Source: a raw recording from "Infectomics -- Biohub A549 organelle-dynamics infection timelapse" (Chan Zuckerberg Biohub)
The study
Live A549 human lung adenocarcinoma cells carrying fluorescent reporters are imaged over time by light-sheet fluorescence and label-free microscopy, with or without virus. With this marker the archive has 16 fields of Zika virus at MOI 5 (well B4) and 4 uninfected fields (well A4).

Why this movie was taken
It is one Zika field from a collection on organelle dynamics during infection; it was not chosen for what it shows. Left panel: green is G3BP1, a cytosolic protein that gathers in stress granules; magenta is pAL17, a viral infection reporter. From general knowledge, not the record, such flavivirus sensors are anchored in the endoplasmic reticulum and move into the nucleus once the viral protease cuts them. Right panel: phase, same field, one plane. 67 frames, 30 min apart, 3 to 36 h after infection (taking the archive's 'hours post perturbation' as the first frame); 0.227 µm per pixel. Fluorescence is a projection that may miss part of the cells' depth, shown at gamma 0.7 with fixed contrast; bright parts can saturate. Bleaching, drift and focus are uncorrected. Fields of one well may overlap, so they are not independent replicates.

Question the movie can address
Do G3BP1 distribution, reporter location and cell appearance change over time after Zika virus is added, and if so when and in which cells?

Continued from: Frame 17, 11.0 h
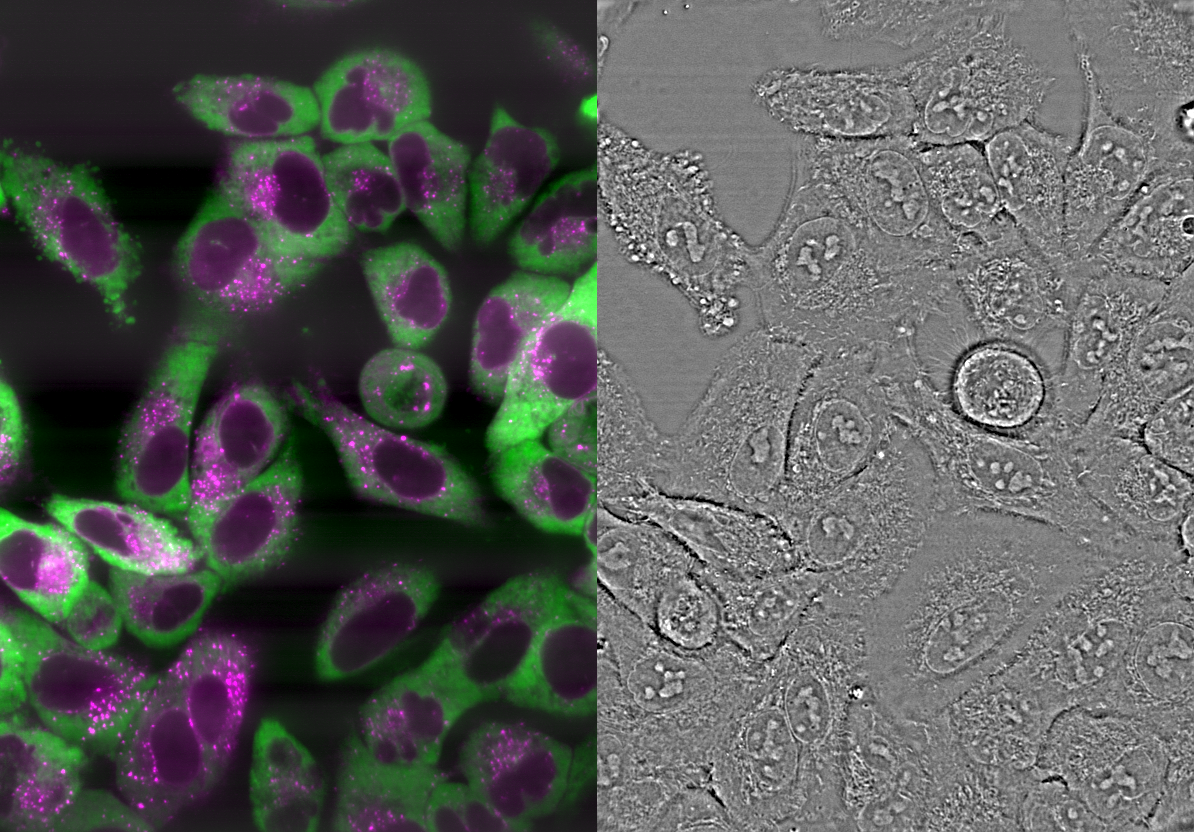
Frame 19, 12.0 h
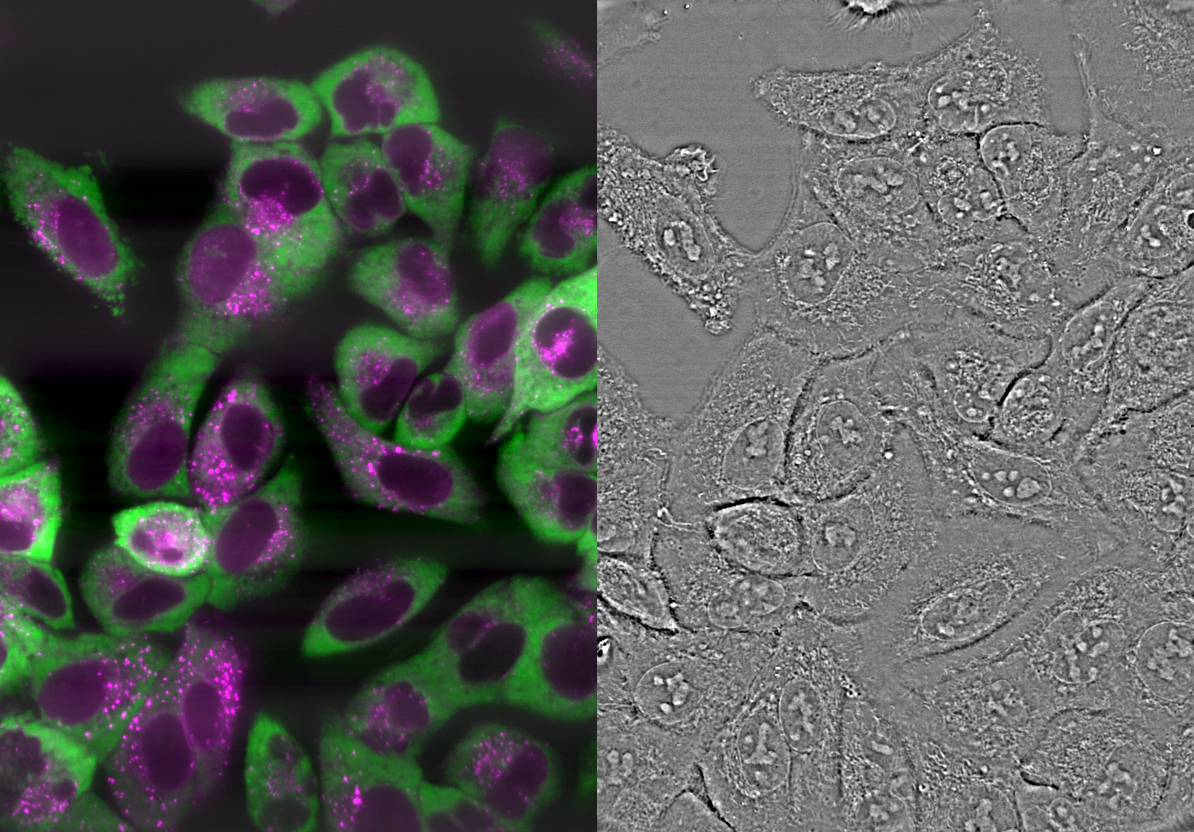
The cell above the reporter-rich spindle cell completes division, so the mitotic machinery still works 12 h after virus was added. It has split into two blebbing daughters by 11.5 h. By 12.0 h one is spreading, with pAL17 puncta beside its nucleus, while its sister stays smaller with an indented nucleus, probably still re-forming. The slow daughter at lower left, round at 11.0 h, now elongates but remains raised in phase.

The G3BP1-bright, reporter-rich cell near the left edge pulls in its long ends by 11.5 h and is a compact oval by 12.0 h. Reporter now overlaps its nucleus, but a contracted cell stacks cytoplasm over the nucleus in projection, so this is not evidence of cleavage; contraction or early mitotic rounding could both explain it.

The leftmost upper cell loses most of its marginal G3BP1 blebs while keeping its nucleus, which favours reversible blebbing over death. Its nucleus and the one in the cell to its right may carry slightly more pAL17, but the difference is too small to call. No stress granules are evident.

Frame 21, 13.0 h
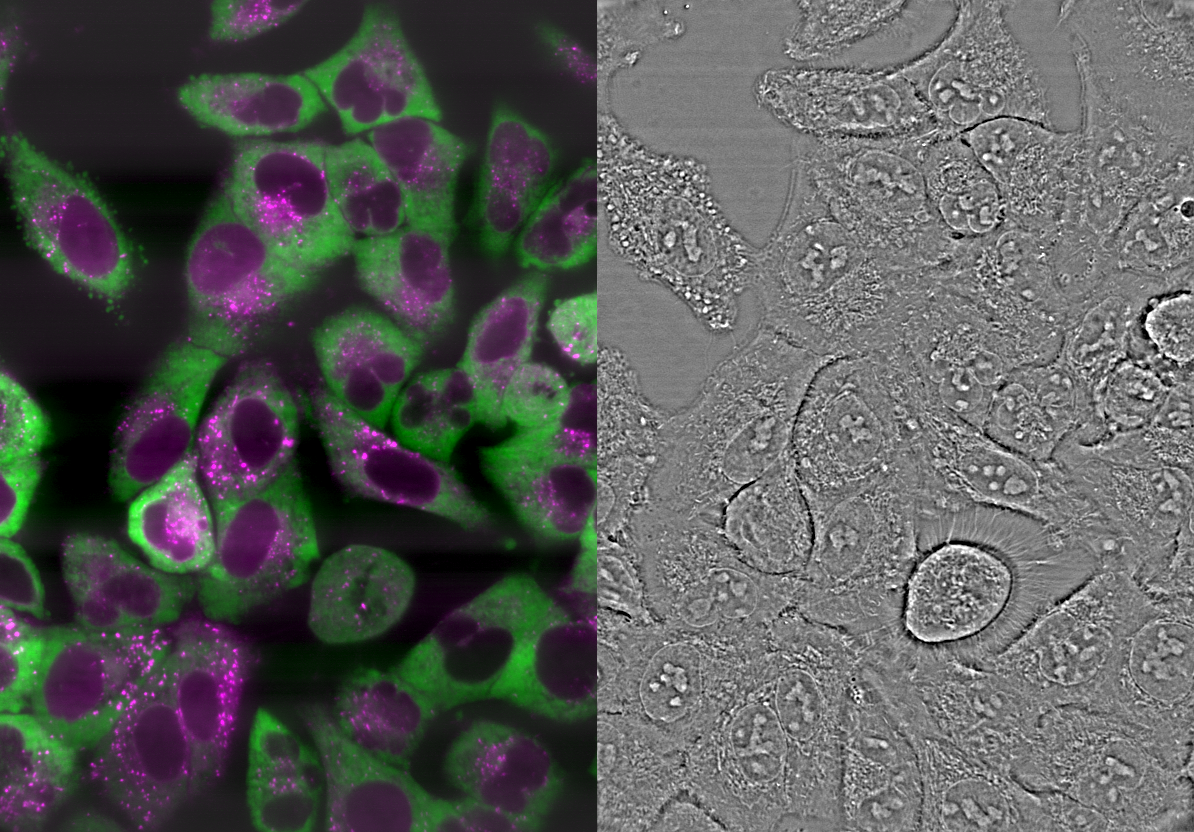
Mitotic entry continues 13 h after virus was added. The spindle-shaped cell below the middle of the field still has a G3BP1-excluding, indented nucleus at 12.5 h. By 13.0 h it is round on retraction fibres, with a narrow G3BP1-poor bar, probably its metaphase plate, and scattered pAL17 puncta. At the right edge, the G3BP1-bright cell loses its clear nucleus by 12.5 h. By 13.0 h two round bodies lie there, possibly its daughters, but their unequal G3BP1 leaves a separate rounding neighbour possible.

The compact reporter-rich cell near the left edge keeps its nucleus, now a crescent around the pAL17 cluster, which favours contraction over the mitotic rounding I considered.

The leftmost upper cell again carries many small blebs around its margin, so its surface instability recurs, though its nucleus persists; stress is possible, death unproven. G3BP1 forms no clear stress granules. In two interphase cells, the flat one at lower left and the one below the reporter-rich spindle cell, nuclear pAL17 has crept to about 1.2–1.3 times the cytoplasm around it, from below 0.8 at 11 h. This may be the first sign of cleavage, but a step this small must persist to count.

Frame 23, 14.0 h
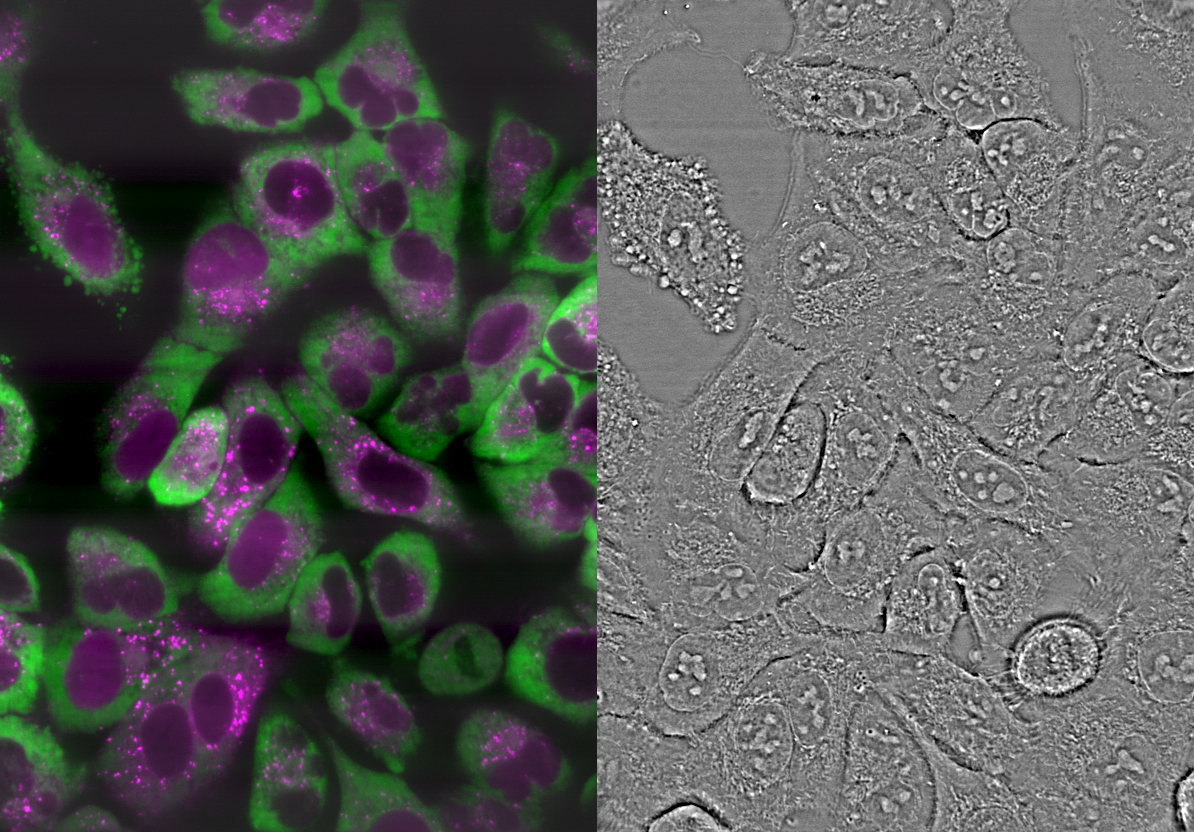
Several interphase nuclei are now filling with pAL17, as expected if viral protease has begun to free the reporter from the ER. In the flat lower-left cell nuclear pAL17 reaches about 1.8 times its surrounding cytoplasm, in the cell below the reporter-rich spindle cell about 1.4 times, and in the cell left of the compact one about 1.3 times. None of these cells has divided, so mitotic mixing does not explain the rise, and the spindle cell's own nucleus stays at half its cytoplasm. G3BP1 forms no clear granules.

Division still runs to completion. The cell in metaphase below the middle of the field is pinching into two blebbing daughters by 13.5 h, and by 14.0 h both have spread and their nuclei exclude G3BP1. Its neighbour to the lower right loses its clear nucleus by 13.5 h and is round with a G3BP1-free bar by 14.0 h, probably metaphase. At the right edge, both round bodies become G3BP1-bright cells with re-formed nuclei, which favours sister cells.

The compact reporter-rich cell elongates, then contracts into an oval wedged between neighbours; its nucleus is no longer distinct, so overlying cytoplasm or mitotic entry could explain the mixed signal. In an upper cell, the pAL17 cluster moves to a spot over its nucleus, probably reporter above, below or in a fold. Blebs on the leftmost upper cell subside at 13.5 h, then return.

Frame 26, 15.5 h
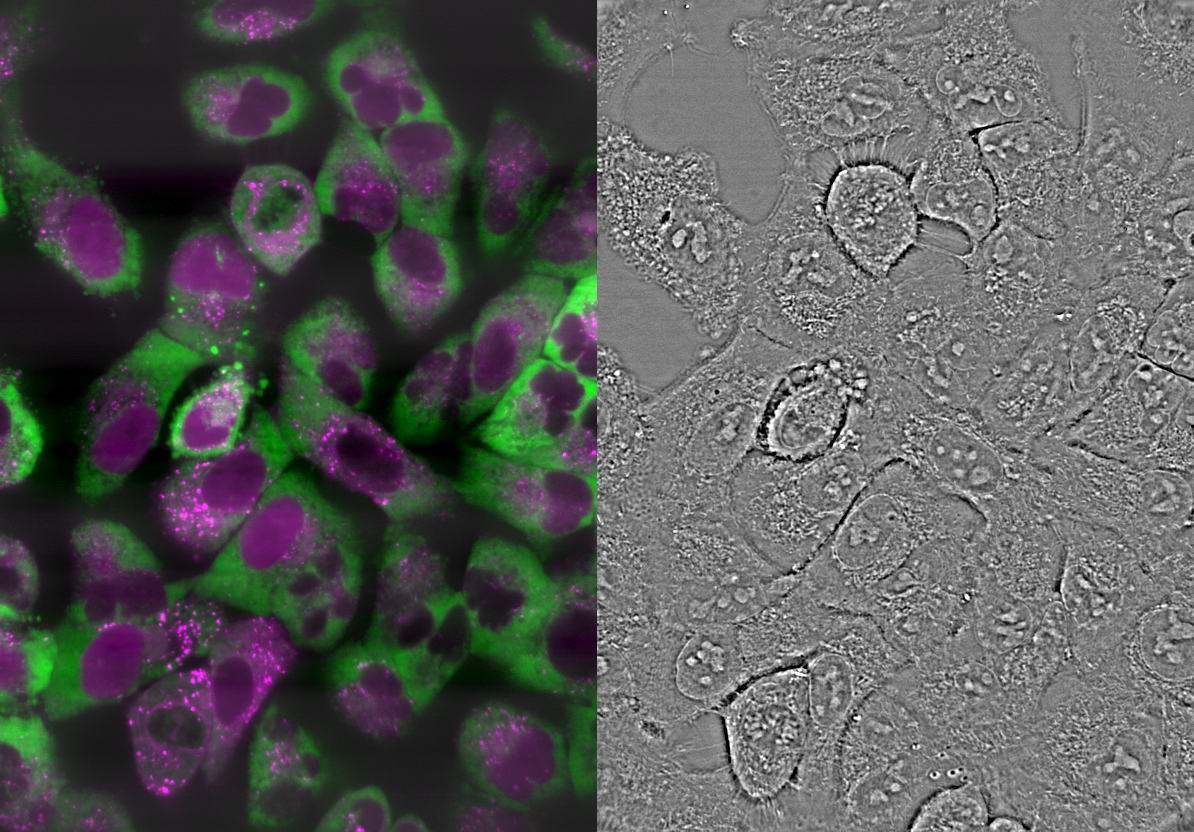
Nuclear pAL17 keeps climbing in single cells, and the first probable stress granules now appear in one of them. The flat lower-left cell and the cell below the puncta-rich one hold their raised nuclear signal. The puncta-rich cell, the reporter-rich spindle cell of earlier notes, joins them: its nucleus goes from half its cytoplasm at 14.0 h to equal by 15.0 h. Another spindle cell to its right stays dark, which argues against a field-wide imaging change and for cleavage cell by cell.

The compact reporter-rich cell blebs at one end by 15.0 h with its nucleus distinct, which rules against mitotic entry. By 15.5 h bright G3BP1 bodies lie in the cell above. Those nearest the compact cell could be shed blebs, but several sit deep in the neighbour's cytoplasm, around its pAL17 puncta, and are more likely stress granules. Its nucleus already carries reporter.

Division continues. The lower metaphase cell has split by 14.5 h and its daughters spread. By 15.5 h the upper cell with the nuclear pAL17 spot rounds up and G3BP1 enters its nuclear region. At lower left, one nucleus of the reporter-rich pair does likewise while its partner stays intact, so these are probably two cells.

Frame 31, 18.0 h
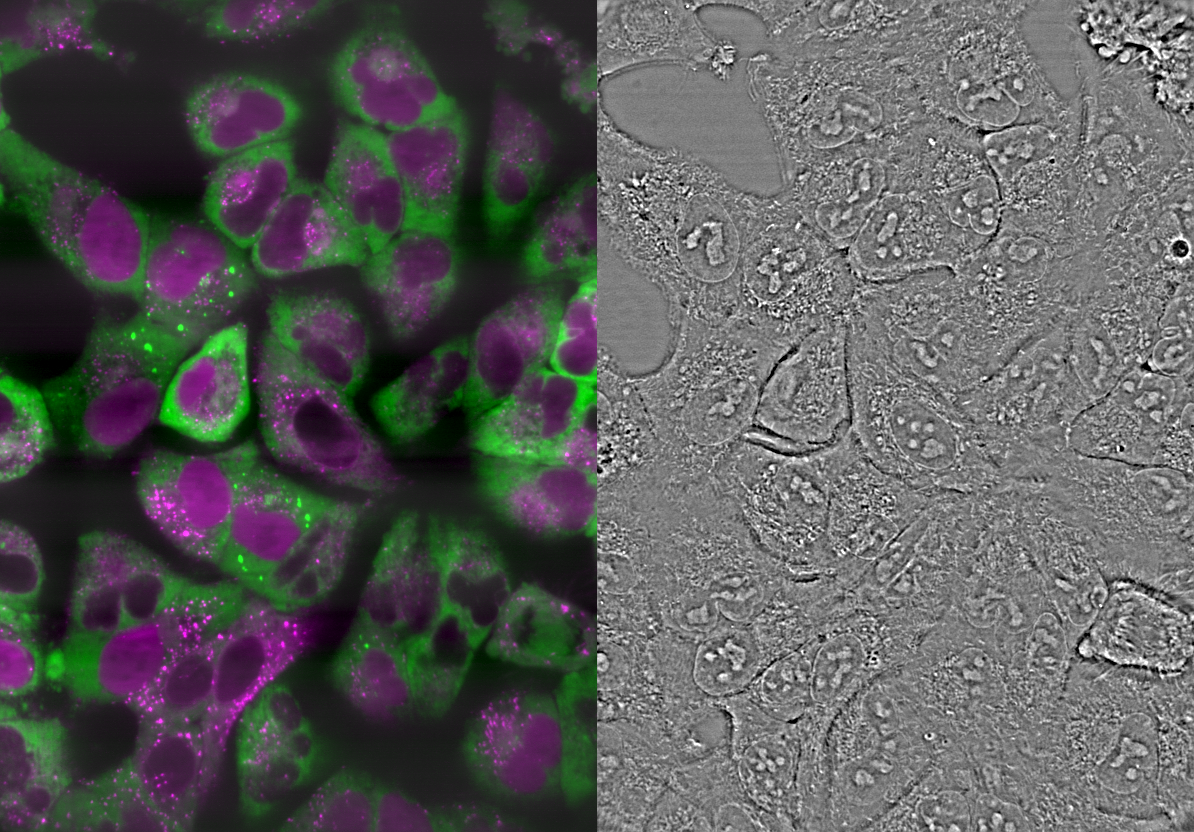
G3BP1 granules, probably stress granules, are now established in a few cells. In the upper cell they persist after its compact neighbour stops blebbing, so they belong to that cell. From 16.0 h similar granules form in the cell below the puncta-rich cell, and by 18.0 h they also lie between the upper cell and its lower-left neighbour. Bright granules across the field go from about 3 at 15.0 h to about 25 at 18.0 h. Their number fluctuates within cells, as in hepatitis C infection, where opposing action of PKR and GADD34 on eIF2α makes granules assemble and dissolve in cycles [PMC7552005]; that mechanism is a guess here.

These cells have nuclear pAL17 that stays brighter than in the nearby spindle cell, which lacks granules. This strengthens the case for viral protease cleavage, though reporter load differs between cells.

The compact cell respreads with an intact nucleus, so its distress was reversible. Both earlier mitoses finish, a cell at the upper right corner rounds and splits between 17.5 and 18.0 h, and a cell at lower right reaches probable metaphase, so division continues alongside this response.

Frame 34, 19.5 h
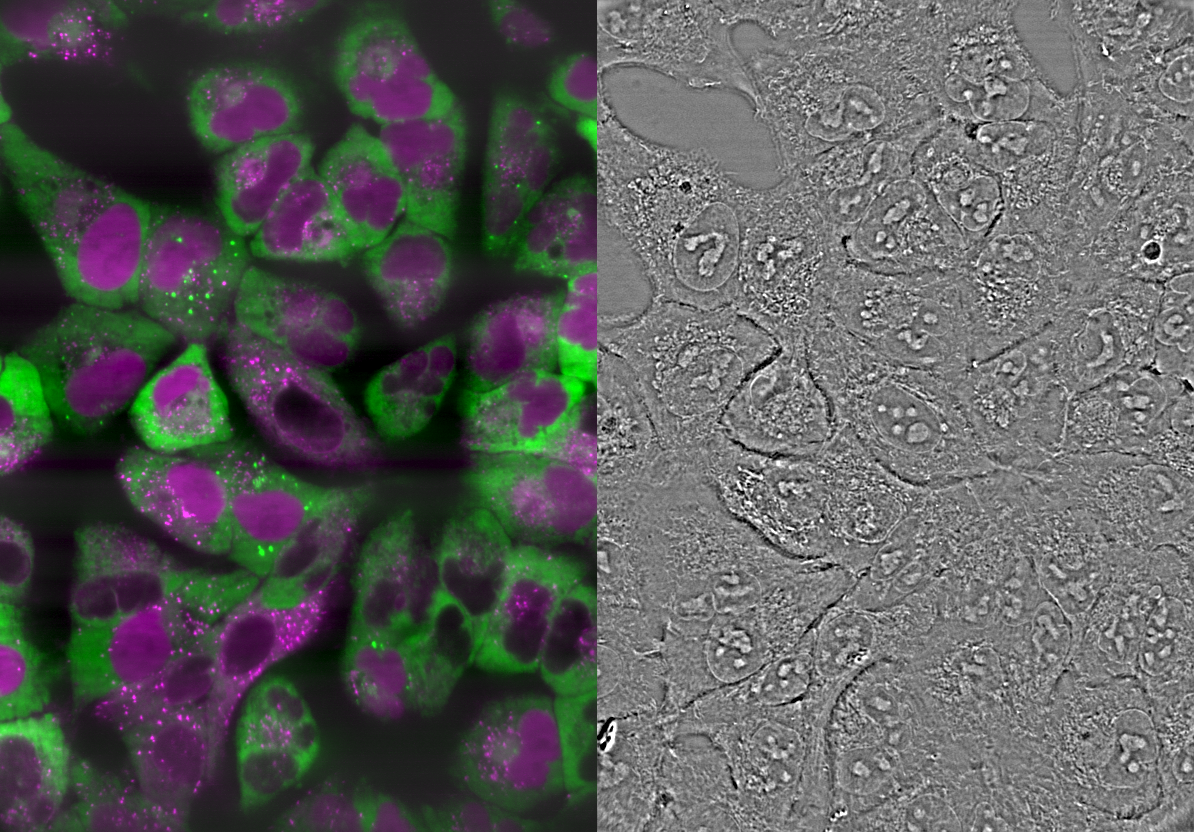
Stress granules are turning over in individual cells instead of building up across the population, as expected if translation is arrested and then recovers, though no marker here measures translation. The lower-left neighbour of the upper granule-bearing cell loses most of its G3BP1 granules by 19.0 h, while the upper cell keeps several. In the cell below the puncta-rich cell, granules become fewer and some gather into larger bodies beside the nucleus, possibly by fusion. Another cell, at lower right of centre, has a small granule at 18.0 h that is brighter by 18.5 h and persists.

Nuclear pAL17 stays raised in the granule-bearing cells and low in the granule-free spindle cell. However, several cells with similarly bright nuclei lack granules, so cleavage, if that is the cause, is not tightly coupled to granule assembly.

The compact cell rounds and blebs at 19.0 h, then respreads with its nucleus intact, again reversible contraction. The lower-right metaphase cell divides by 18.5 h and its daughters flatten.

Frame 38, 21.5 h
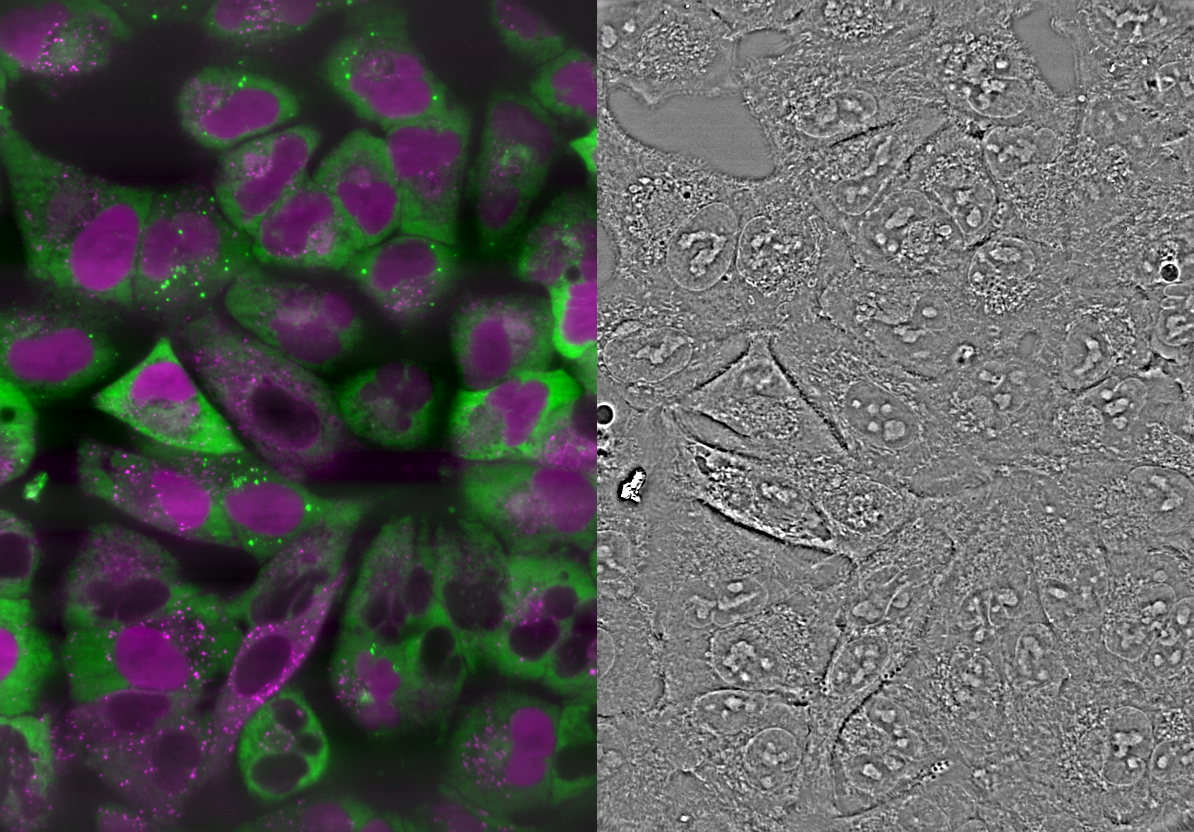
Small G3BP1 granules are now probably forming in more cells, so the stress response is spreading, though not synchronously. By 21.0–21.5 h, specks lie near the margins of several upper cells that had few or none at 19.5 h. Their nuclei already carried raised pAL17, so granules may follow viral activity in those cells, but peripheral specks could also be protrusion tips.

In the cell below the puncta-rich cell, the large granules beside its nucleus are lost by 20.0 h, while a cluster on the other side and one granule near the margin persist. Granules within one cytoplasm therefore differ in lifetime, which weakens the idea of a single cell-wide cycle of translational arrest and recovery. The granule-free spindle cell keeps its low nuclear pAL17.

The compact cell blebs all around its margin from 20.0 to 21.0 h, then spreads into a smooth triangle by 21.5 h with its nucleus intact, another reversible contraction. No new mitosis is evident; two hours is too short to call this an arrest.

